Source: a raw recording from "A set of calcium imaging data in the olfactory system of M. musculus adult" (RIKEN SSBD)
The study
Two-photon GCaMP imaging in living adult mice, at several stages of the olfactory system, compares activity during nasal airflow and during odors at several dilutions.

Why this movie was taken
It is one trial of a concentration series with valeraldehyde and benzaldehyde mixtures and no-odor blanks. The mouse is tracheotomized and artificially sniffed, one cycle per 0.6 s (inferred). GCaMP3 reports calcium in mitral/tufted cells of the olfactory bulb (dendrites in glomeruli, inferred). The odor is a mixture containing valeraldehyde, 1:900 (inferred from the file label; proportions unknown). Stimulus times are not recorded; onset is put at about 55 s from signal timing in sampled trials of the series, offset is unknown, and there is no sniff trace. Both panels show the same 509 x 24 µm strip, 0.66 µm per pixel, enlarged 3x. Top: fluorescence in gray. Bottom: dF/F against the mean of 48-53 s, blurred 4 µm: black no change, red +30%, yellow +80%, white +150% or more, blue -25%, cyan -50%. There are 207 frames, 0.106 s apart, each the mean of 3 scans, covering 48.0 to 69.8 s of a 73 s recording. Motion and bleaching are not corrected, so small changes may be artifacts.

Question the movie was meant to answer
Does mitral/tufted calcium change during the trial and, if so, where along the strip, when, in which direction, and with any relation to the sniff cycle?

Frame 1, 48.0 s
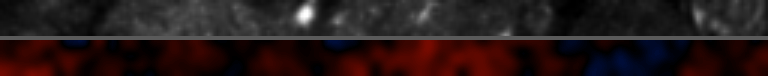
The strip crosses the olfactory bulb of a living mouse, where GCaMP3 reports calcium in mitral and tufted cells, probably mainly in their apical dendritic tufts. In the bulb generally, sensory neurons expressing the same odorant receptor converge on a glomerulus and release glutamate onto these tufts. Depolarization and spiking admit calcium, while periglomerular and granule cells inhibit the output. Airflow can drive this circuit even without odor, because sniffing delivers odorant in pulses and some sensory neurons respond to mechanical force. With sniffing imposed every 0.6 s through the tracheotomy, the trial asks which glomeruli a valeraldehyde-containing mixture excites or suppresses, and whether calcium follows the sniff.

The bulb is now in its pre-odor state, about 7 s before the estimated onset. Broad, finely textured patches of neuropil, separated by dimmer gaps, are probably neighboring glomeruli. The very bright compact body beside one patch could be a tufted-cell soma or a thick dendrite, but its brightness alone does not show that it is active. Calcium sits only modestly above the baseline mean in the central neuropil and at one end, and slightly below it in a dim gap. This could be resting or airflow-driven fluctuation, but noise, motion or early bleaching could do the same, and one frame cannot reveal sniff locking.

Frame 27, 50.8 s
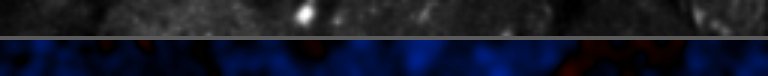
The mitral and tufted cells remain in their pre-odor state, with no sustained calcium change in any glomerulus, but their signal pulses regularly. The central neuropil peaks near 48.1, 48.6, 49.3, 49.9 and 50.4 s, swinging about 7% either side of its mean, so one cycle lasts 0.6 s, the inferred artificial sniff. The other patches swing 4-6% at the same period, and the elevation at 48.0 s was simply one crest; 50.8 s falls near a trough. The dim gap lags the central neuropil by nearly 0.1 s, which is why it is still near baseline as its neighbors dip.

Airflow probably drives much of this: in other mouse bulbs, receptor-neuron terminals and tufted cells lock to sniffing without odor [PMC7378796]. Uniform brightness noise would not give regions different delays or leave the very bright body almost steady, at under 2%, and sideways movement is below 0.1 µm, too little to produce the swings. Depth movement was not measured and could still contribute, especially where dark gaps pulse too. This rhythm is the background an odor response must exceed.

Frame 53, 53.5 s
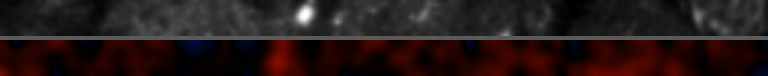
The mitral and tufted cells are still in their pre-odor state, about 1.5 s before the estimated onset, and no glomerulus has begun a sustained response. The same 0.6 s pulsation continues with nearly constant size: the central neuropil crests at 51.1, 51.7, 52.2, 52.9 and 53.4 s at about +4-7% and dips to about -6 to -9% between. The area around its bright process swings most, about 10% either side of its mean, and always returns.

So steady a period fits airflow entering the nose on each artificial sniff and exciting receptor neurons, though the missing sniff trace prevents direct matching and depth movement at the same period remains possible. The cycle average drifts down by only a few percent, so bleaching is slow at most. The strongest rise now, about +10% in the neuropil between the broad patch and the very bright body, coincides with the shared crest; one crest does not establish activation there.

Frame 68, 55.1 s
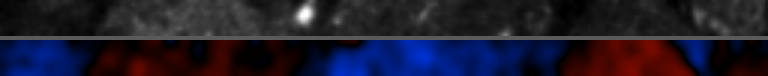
The mitral and tufted cells may be starting their odor response: calcium now moves in opposite directions in neighboring presumed glomeruli. The strip was still pulsing together with each 0.6 s cycle, and every region lay in a shared trough at 55.0 s, including the broad patch at about -7% and the central neuropil at -14%. By 55.1 s the dim territory has jumped to about +11% and the broad patch to +4%, while the central neuropil and one end stay near -10%.

This rise fills the dim territory and stops near its borders, so what I treated as a dim gap may be a weakly labeled glomerulus. Before odor this territory followed the central neuropil by almost 0.1 s; now it rises first, which argues against the shared pulsation. Receptor-specific sensory input probably excites its tufts. The central low is about the depth of a trough added to a slight downward drift, so it is not yet evidence of inhibition. Timing fits the estimated onset; persistence must confirm it.

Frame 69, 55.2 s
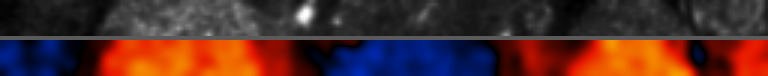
The mitral and tufted cells are now clearly responding, with calcium rising sharply in selected glomeruli. Within about 0.1 s the broad patch beside the bright body goes from barely raised to about +45%, and the dim territory farther along, which began rising slightly earlier, reaches about +50%. The neuropil beyond it, at the strip's end, climbs more weakly, to about +25%. Both large rises exceed every pre-odor swing, and raw fluorescence brightens while texture and the bright body hold position, so movement is unlikely. The dim territory is therefore probably a glomerulus, as suspected.

So steep a rise suggests a synchronous burst of sensory input, probably from one inhalation, driving tuft depolarization and spiking. Odor is the likely cause: in the no-odor blank of this series these regions have not risen at this moment, although they do show a later, smaller rise, so airflow change or residual odor may add to the response. The dim territory's small lead, a single 0.1 s step, could reflect more sensitive receptors or stronger input. Central neuropil stays about 11% below baseline between excited neighbors, which fits receptor-specific input with possible lateral inhibition, but its dip has not deepened.

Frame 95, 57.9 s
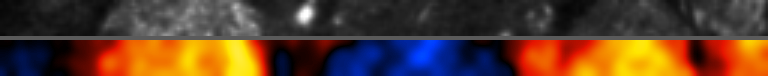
The odor response has peaked and is starting to decline, though receptor input still holds calcium well above baseline in the same glomeruli. The broad patch passed +80% by 55.3 s, averaged about +120% on the sniff crests at 55.9 and 56.5 s with spots at or above +150%, and falls to about +60% in the present trough. The dim glomerulus plateaued near +100% on its crests and declined less. Averaged over each sniff, the broad patch goes from about +115% to +75% and the dim one from +95% to +85%. Receptor-neuron adaptation, presynaptic inhibition of their terminals or granule-cell inhibition could lower tuft drive.

Both glomeruli pulse every 0.6 s on top of this, by 6-7% of their fluorescence against about 4% before odor, while the central swing shrinks. That selectivity favors calcium entry on each inhalation.

A ring-shaped profile about 20 µm across, beside the dim glomerulus, peaked near +70% and then fell. It is probably a tufted-cell soma with a GCaMP-poor nucleus. The very bright body changed little.

The central neuropil has stayed below baseline for almost 3 s, about -10% on average and deepest around its thin process. The same region rises during this period in the blank trial, which strengthens the case for suppression by lateral inhibition or lost tonic drive, although it had already drifted to about -5% before onset.

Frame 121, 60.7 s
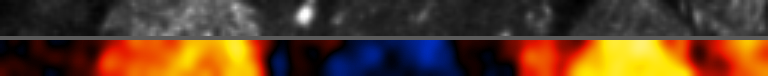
Receptor input is still driving the same glomeruli nearly 6 s after the estimated onset, but their time courses are separating. The dim glomerulus crests near +96% at 58.3 s and still reaches +85% now; the broad patch's crests shrink from +82% to about +58%. Averaged over each sniff, the broad patch has lost about a third of its rise since 57.9 s, the dim glomerulus only about a tenth. The broad patch's tufts are probably losing drive through receptor adaptation or presynaptic inhibition.

Every 0.6 s both glomeruli dip and recover, with broad-patch troughs at 58.0, 58.6, 59.1, 59.8 and 60.4 s, so 57.9 s was one sniff trough within a slower decline. This period fits sniff-paced input. The ring-shaped soma, central neuropil and nonresponding end swing in step, which shared airflow drive or some depth movement could explain; the excited glomeruli swing by a larger fraction of their fluorescence.

The central neuropil lightens to about -5% and deepens to about -13% with each cycle, yet its sniff average stays near -10%, supporting sustained suppression by lateral inhibition or lost tonic drive; slow baseline drift could contribute.

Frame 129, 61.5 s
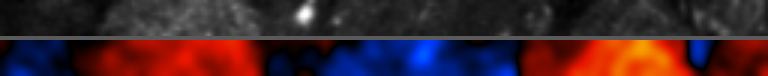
The excited glomeruli pass one more ordinary sniff cycle and then fall well below any trough since the response began, so their drive is probably ending. The broad patch dips to about +33% at 60.9 s, recovers to +58% at 61.2 s and drops to about +22%. The dim glomerulus returns to about +82% at the same crest and ends near +45%; the neuropil beyond it falls from about +45% to +10%.

The dip at 60.9 s and crest at 61.2 s keep the 0.6 s rhythm, but the fall after it goes much further in the excited glomeruli. The central neuropil makes only its usual swing, reaching about -12%, so shared movement or brightness change cannot explain the larger loss. In other trials of this series, including the blank, the response also starts to fall at about this moment. Odor or airflow offset is therefore more likely than adaptation alone. A loss this large in about 0.3 s is compatible with GCaMP3 and calcium clearance once drive stops.

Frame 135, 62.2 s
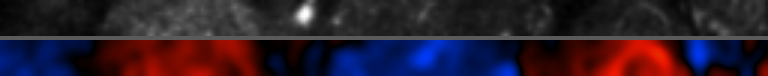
The excited glomeruli have lost most of their odor response. The broad patch falls to about +13% at 61.7 s, recovers only to +32% at 61.9 s and returns to about +15%. The dim glomerulus falls from about +45% to +27-33% and then to +21%, and the neuropil beyond it reaches baseline. Receptor drive has probably dropped through odor offset, with GCaMP3 and calcium clearance lagging behind, because signals collapse at this same time across the series, including the blank. The dim glomerulus keeps its highest signal along an arched profile, perhaps a dendrite clearing calcium more slowly.

The 0.6 s rhythm runs through the collapse, with low points near 60.9, 61.7 and 62.2 s. The central neuropil now crests at baseline for the first time since onset and its sniff average rises from about -9% to -5%. Release from lateral inhibition as its neighbors fall quiet could lift it, but the gain is small and brief: by 62.2 s it is back near -12%, deepest around its thin process.

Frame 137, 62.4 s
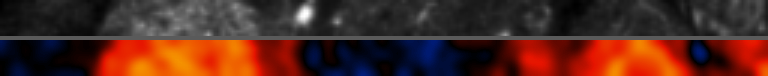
Mitral and tufted cells in the excited glomeruli are being driven again, so their calcium climbs steeply instead of continuing to fall. The broad patch leads, rising from about +15% to +26% within 0.1 s and then to about +46%. The dim glomerulus changes little at first, then reaches about +40%. The ring-shaped soma rises to about +25% and the neuropil at the strip's end to +20%.

The timing fits the next 0.6 s sniff, and the nonresponding end and central neuropil also brighten. However, their fluorescence gains only about 6-9%, against roughly a quarter in the broad patch, while texture and the bright body hold position. Uniform brightness scaling cannot explain that difference, favoring a real calcium pulse, although uneven depth movement remains possible.

In the blank these glomeruli stay near baseline at this time, so shared airflow does not explain the rise. If the odor ended near 61.3 s, this could be an off response, rebound from inhibition or drive by lingering odor; a few bulb glomeruli are known to respond to odor offset [PMC3578271]. Central neuropil is again only slightly below baseline, close to its previous crest.

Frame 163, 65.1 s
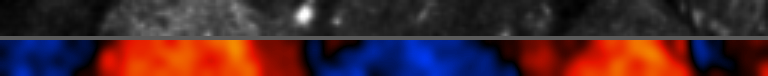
The same glomeruli are excited a second time, about 7-10 s after the estimated onset, and this wave builds over several sniffs rather than arriving at once. The broad patch's crests climb from +58% at 62.5 s to about +75% at 63.7 and 64.3 s, then ease to +68% at 64.9 s; its sniff average goes from about +40% to nearly +60% before declining. The dim glomerulus follows, cresting near +68% and now at about +40%. The strip's end joins weakly, at about +15% on average.

Every 0.6 s both glomeruli dip, now by about 10% of their fluorescence either side of the mean, more than during the first response and nearly twice the central swing. That favors sniff-paced calcium entry in the excited tufts over shared movement. A blank trial shows no second wave here, and other odor trials show it in some glomeruli only, so it probably follows the odor: an off response, rebound as inhibition relaxes, or lingering odor at a lower concentration. The movie cannot separate these.

The central neuropil averages about -9% and is again lowest around its thin process, which fits continuing suppression, although slow drift remains an alternative.

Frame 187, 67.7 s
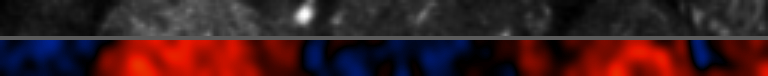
Mitral and tufted calcium stays above baseline in the same glomeruli nearly 13 s after the estimated onset, but the second wave of excitation is declining. The broad patch's crests fall from about +61% at 65.5 s to +46% at 67.3 s and its troughs from +35% to about +23%; its sniff average drops from about +52% to +33%. The dim glomerulus follows, from about +48% to +33%. In its troughs an arched profile stays highest, fitting a dendrite with stronger drive or slower clearance. Clearing odor, a fading off response or receptor adaptation could each lower the drive.

Dips recur every 0.6 s, at 65.2, 65.8, 66.4, 67.0 and 67.6 s in the broad patch, supporting sniff pacing. The nonresponding end and central neuropil swing too, by 3-6% against about 10% in the excited glomeruli, so shared airflow drive or depth movement contributes only part.

The central neuropil's sniff average recovers from about -8% to -3% as the excitation fades. That argues against substantial bleaching there and fits suppression easing with the activity of its neighbors.

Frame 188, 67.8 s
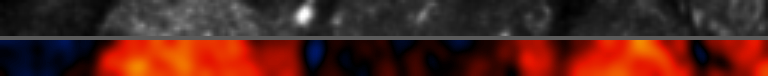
Mitral and tufted calcium climbs out of the 67.7 s trough within about 0.1 s, still on top of the sustained response. The broad patch goes from about +25% to +40% and the dim glomerulus from about +22% to +37%, with local spots near +55%, and the neuropil at the strip's end roughly doubles its small rise, to about +20%.

Another inhalation probably delivered this pulse, which falls on the next 0.6 s cycle. The central neuropil rises with it, from about -4% to +3%, a gain of 7% of its fluorescence against 11-12% in the two excited glomeruli; the nonresponding end gains about 3%. Part of the step may therefore be airflow drive or depth movement shared by the strip, with additional calcium entry in the excited tufts. Uniform scaling does not fit these differences, and no sideways shift is evident.

With the central neuropil slightly above baseline at this crest, suppression there is now weak or gone. The persistent excitation of selected glomeruli remains secure.

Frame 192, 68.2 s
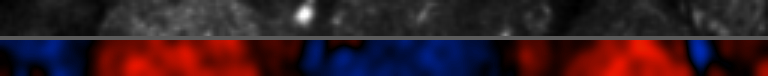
The mitral and tufted cells pass a brief calcium peak at 67.9 s and drop into another trough, with the response still present beneath it. The broad patch and dim glomerulus reach about +46%, then fall to about +20-23%. The neuropil at the strip's end loses most of its rise, dropping from about +20% to +5%.

This trough follows the previous one by one 0.6 s sniff cycle, so falling receptor drive between inhalations could contribute. The central neuropil dims by roughly 9% over the same 0.3 s, so airflow drive or depth movement shared across the strip probably supplies part of the fall. The excited glomeruli lose about 16-18% of their fluorescence, leaving room for a real calcium decay of their own.

The central neuropil is again below baseline, at about -7%, but this is the low phase of its cycle around an average of only -2%, so suppression there is weak at most.

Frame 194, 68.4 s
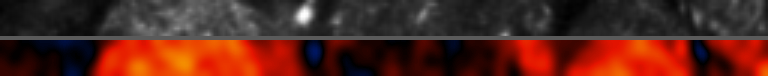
Mitral and tufted cells receive another apparent pulse of drive, so the responding glomeruli still follow the 0.6 s sniff period. The broad patch creeps from about +20% to +24%, then jumps to about +41%; the dim glomerulus reaches about +35%, and the ring-shaped soma nearly +30%.

The rise has two parts. The central neuropil brightens first, by about 6%, returning near baseline while the broad patch barely changes. The broad patch then gains about 14% as the central neuropil adds 5%. This order is a delay that recurs on each sniff: about 0.03 s in the broad patch and 0.08 s in the dim glomerulus before odor, and about 0.05 and 0.08 s in the second wave. Rigid movement or brightness change would not readily give different delays, so the order fits calcium arriving at different sniff phases in different glomeruli, with some depth movement still possible. Neuropil between the broad patch and the bright body also climbs, to about +20%, perhaps through neighboring dendrites or out-of-focus light.

Excitation of the same glomeruli thus persists, but the central dip again proves to be one phase of the cycle.

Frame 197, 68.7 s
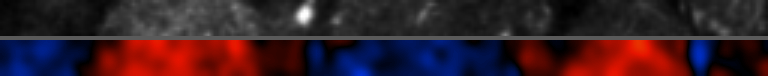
Mitral and tufted calcium falls back into a trough after the latest apparent pulse, while the same two glomeruli stay excited. The broad patch holds near +43% at 68.5 s, then drops to about +22% by now. The dim glomerulus declines slightly less, from about +38% to +23%. The neuropil at the strip's end falls from about +20% to near baseline, so its tufts probably get weaker or briefer drive.

This low follows the one at 68.2 s by about one 0.6 s cycle, supporting sniff-paced input. The drop is not purely calcium clearance in excited tufts: around 68.6 s the central neuropil, nonresponding end and dark gap beside the dim glomerulus dim together with the broad patch, by 4-8%, as shared airflow drive or depth movement would produce. Afterwards the broad patch loses another 7% while the central neuropil loses about 3%, which better fits calcium decay between inhalations. The central neuropil's renewed dip, to about -8%, belongs to the same cycle and leaves any suppression weak.

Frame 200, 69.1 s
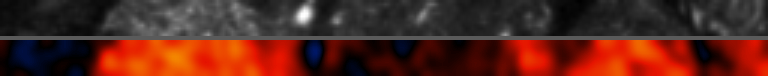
Mitral and tufted cells in the excited glomeruli receive another apparent pulse of drive, about 14 s after the estimated onset. The broad patch and dim glomerulus first sink slightly, to about +18-19% at 68.8 s, then climb by now to about +41% and +35%. The neuropil at the strip's end rises from near baseline to about +20%.

The central neuropil is already brightening at 68.8 s, while the excited tufts still decline, and gains about 8% more by 69.0 s, the usual order within a sniff. From 69.0 to 69.1 s the central neuropil and nonresponding end hardly change, while the two excited glomeruli gain another 8-11%. This selectivity favors calcium entry after an inhalation, and the crest falls one sniff cycle after that at 68.5 s.

The central neuropil now sits slightly above baseline at its crest and averages only about -2% over the cycle, so suppression there has largely gone.

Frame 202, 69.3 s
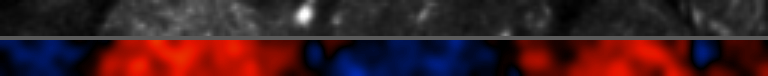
Mitral and tufted calcium signal turns down again after the 69.1 s high, while the response persists in the same glomeruli. The broad patch slips from about +41% to +37% and then +26%, and the dim glomerulus from about +35% to +23%. The neuropil at the strip's end again loses most of its rise, from about +19% to +6%.

Waning receptor drive after an inhalation may contribute, and the fall begins about one sniff cycle after the drop at 68.6 s. However, the non-excited central neuropil goes from slightly above baseline to about -7% in the same 0.2 s, losing as large a fraction of its fluorescence as the broad patch, about 11%. Unlike the late part of the 69.1 s rise, this fall therefore shows no selectivity for excited tufts. Airflow-driven activity common to all glomeruli or depth movement probably supplies much of it.

The central dip has returned, but its timing with this shared dimming does not strengthen the case for inhibition.

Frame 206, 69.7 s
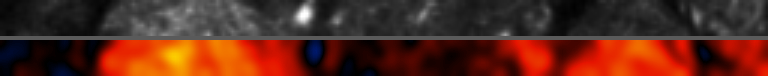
Mitral and tufted cells in the excited glomeruli receive another apparent pulse of drive nearly 15 s after the estimated onset. The broad patch sinks to about +20% at 69.4 s, then climbs to about +48%, while the dim glomerulus goes from about +17% to +37%. This is the broad patch's highest crest since 66.7 s, but the sniff average, near +30%, is still well below that at 65-66 s, so the response has declined and now perhaps levels off.

The order seen in the last rises repeats. The central neuropil and nonresponding end brighten by about 10% first, while the broad patch gains about 4%. The broad patch then gains 13%, against 7% centrally, and keeps rising as the central neuropil levels off just above baseline. That selectivity fits calcium entry after an inhalation, on a background of airflow drive or depth movement shared by the strip.

High points at 67.9, 68.5, 69.1 and now 69.7 s are about 0.6 s apart. Sniff pacing is therefore likely, but unproven without a sniff trace; central suppression is no longer evident.

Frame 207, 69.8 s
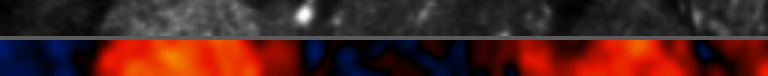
Mitral and tufted calcium signal turns down from the 69.7 s high, with excitation still in place as the movie ends. The broad patch slips from about +48% to +39% and the dim glomerulus from about +37% to +31%, while the neuropil at the strip's end again loses proportionally most of its rise, from about +19% to +11%.

This downturn comes about one 0.6 s cycle after the one following 69.1 s, so drive fading between inhalations could contribute. However, the central neuropil drops from just above baseline to just below it, and the nonresponding end to about -5%. These unexcited regions lose as large a fraction of fluorescence as the broad patch, about 6% in 0.1 s, so shared airflow drive or depth movement probably dominates this step.

Across the trial, excitation of selected glomeruli is secure and came in two waves, the first collapsing at about 61.3-62.2 s and the second building afterwards and slowly declining. The 0.6 s pulsation ran throughout, including before odor, and was larger in excited glomeruli. The central neuropil averaged about 10% below baseline during the first wave and recovered as the second faded, so suppression is plausible rather than proven.

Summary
In the olfactory bulb generally, receptor-specific sensory axons excite mitral and tufted dendrites in glomeruli, while local interneurons restrain them. GCaMP3 reports the resulting calcium. From 48.0 to 55.0 s the whole strip only pulsed, by about 4-7% every 0.6 s. At 55.1-55.2 s calcium rose steeply in two presumed glomeruli, the broad patch beside the very bright body and a dimmer glomerulus farther along, with a weaker rise at the strip's end. The broad patch averaged about +120% at 55.9 s, with spots at +150% or more, and declined steadily; the dim glomerulus crested near +100% and held better. Both collapsed between 61.3 and 62.2 s, to about +15-20%. A second wave then built over several sniffs, to crests near +75% and +68% at 63.7-64.3 s, and slowly declined to about +39% and +31% at 69.8 s. The central neuropil averaged about 10% below baseline during the first wave and recovered as the second faded.

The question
The movie answers most of this. Calcium clearly rises in the broad patch and dim glomerulus and, more weakly, at the strip's end; the 55.2, 57.9, 65.1 and 69.8 s frames show it. Odor is the likely main cause, but a blank trial of the series shows a smaller rise in the same glomeruli between about 55.6 and 61.5 s, so airflow change or residual odor may contribute. The blank has no second wave. A modest decrease in the central neuropil is present from onset to about 65 s and gone by 69 s; the blank shows an increase there instead. Calcium follows a steady 0.60 s period throughout, matching the inferred sniff, and also before odor and in the blank. Swings in the excited glomeruli grow from 4-5% of fluorescence before odor to 6-7% in the first wave and 9-10% in the second, while central swings do not grow. Sideways movement and uniform brightness change cannot explain this; depth movement and the absent sniff trace leave locking very likely rather than proven.

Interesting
1. Excitation came in two waves. In other trials of the series the first also ends near 61.3 s, which suggests odor offset, and the second appears in some glomeruli and odor trials but not in the blank. Off responses, known in a few bulb glomeruli [PMC3578271], rebound from inhibition or lingering odor could explain it. Confidence is high for the waves, low for the cause. Record odor concentration at the nose, vary odor duration and image receptor terminals: lingering odor should keep the terminals active.

2. Central neuropil dipped between excited glomeruli and recovered as they quieted. Lateral inhibition could do this; in awake mice stronger glomerular excitation accompanies stronger suppression in other glomeruli [PMC11908152]. A drift to about -5% before onset weakens the case, and the other odor trials show little dip. Confidence is moderate. Repeat the trial, add a calcium-insensitive red marker and block GABA-A receptors locally.

3. Sniff phase shifted with odor. Before onset the broad patch and dim glomerulus pulsed about 0.03 and 0.08 s after the central neuropil; in the first wave they pulsed about 0.02 s ahead, and afterwards they lagged again by 0.05 and 0.08 s. The blank shows no such large shift. Earlier odor-driven spiking in each sniff could explain it, although the central reference could also have moved. Confidence is moderate. Record sniff pressure, correct depth movement and vary the sniff period.

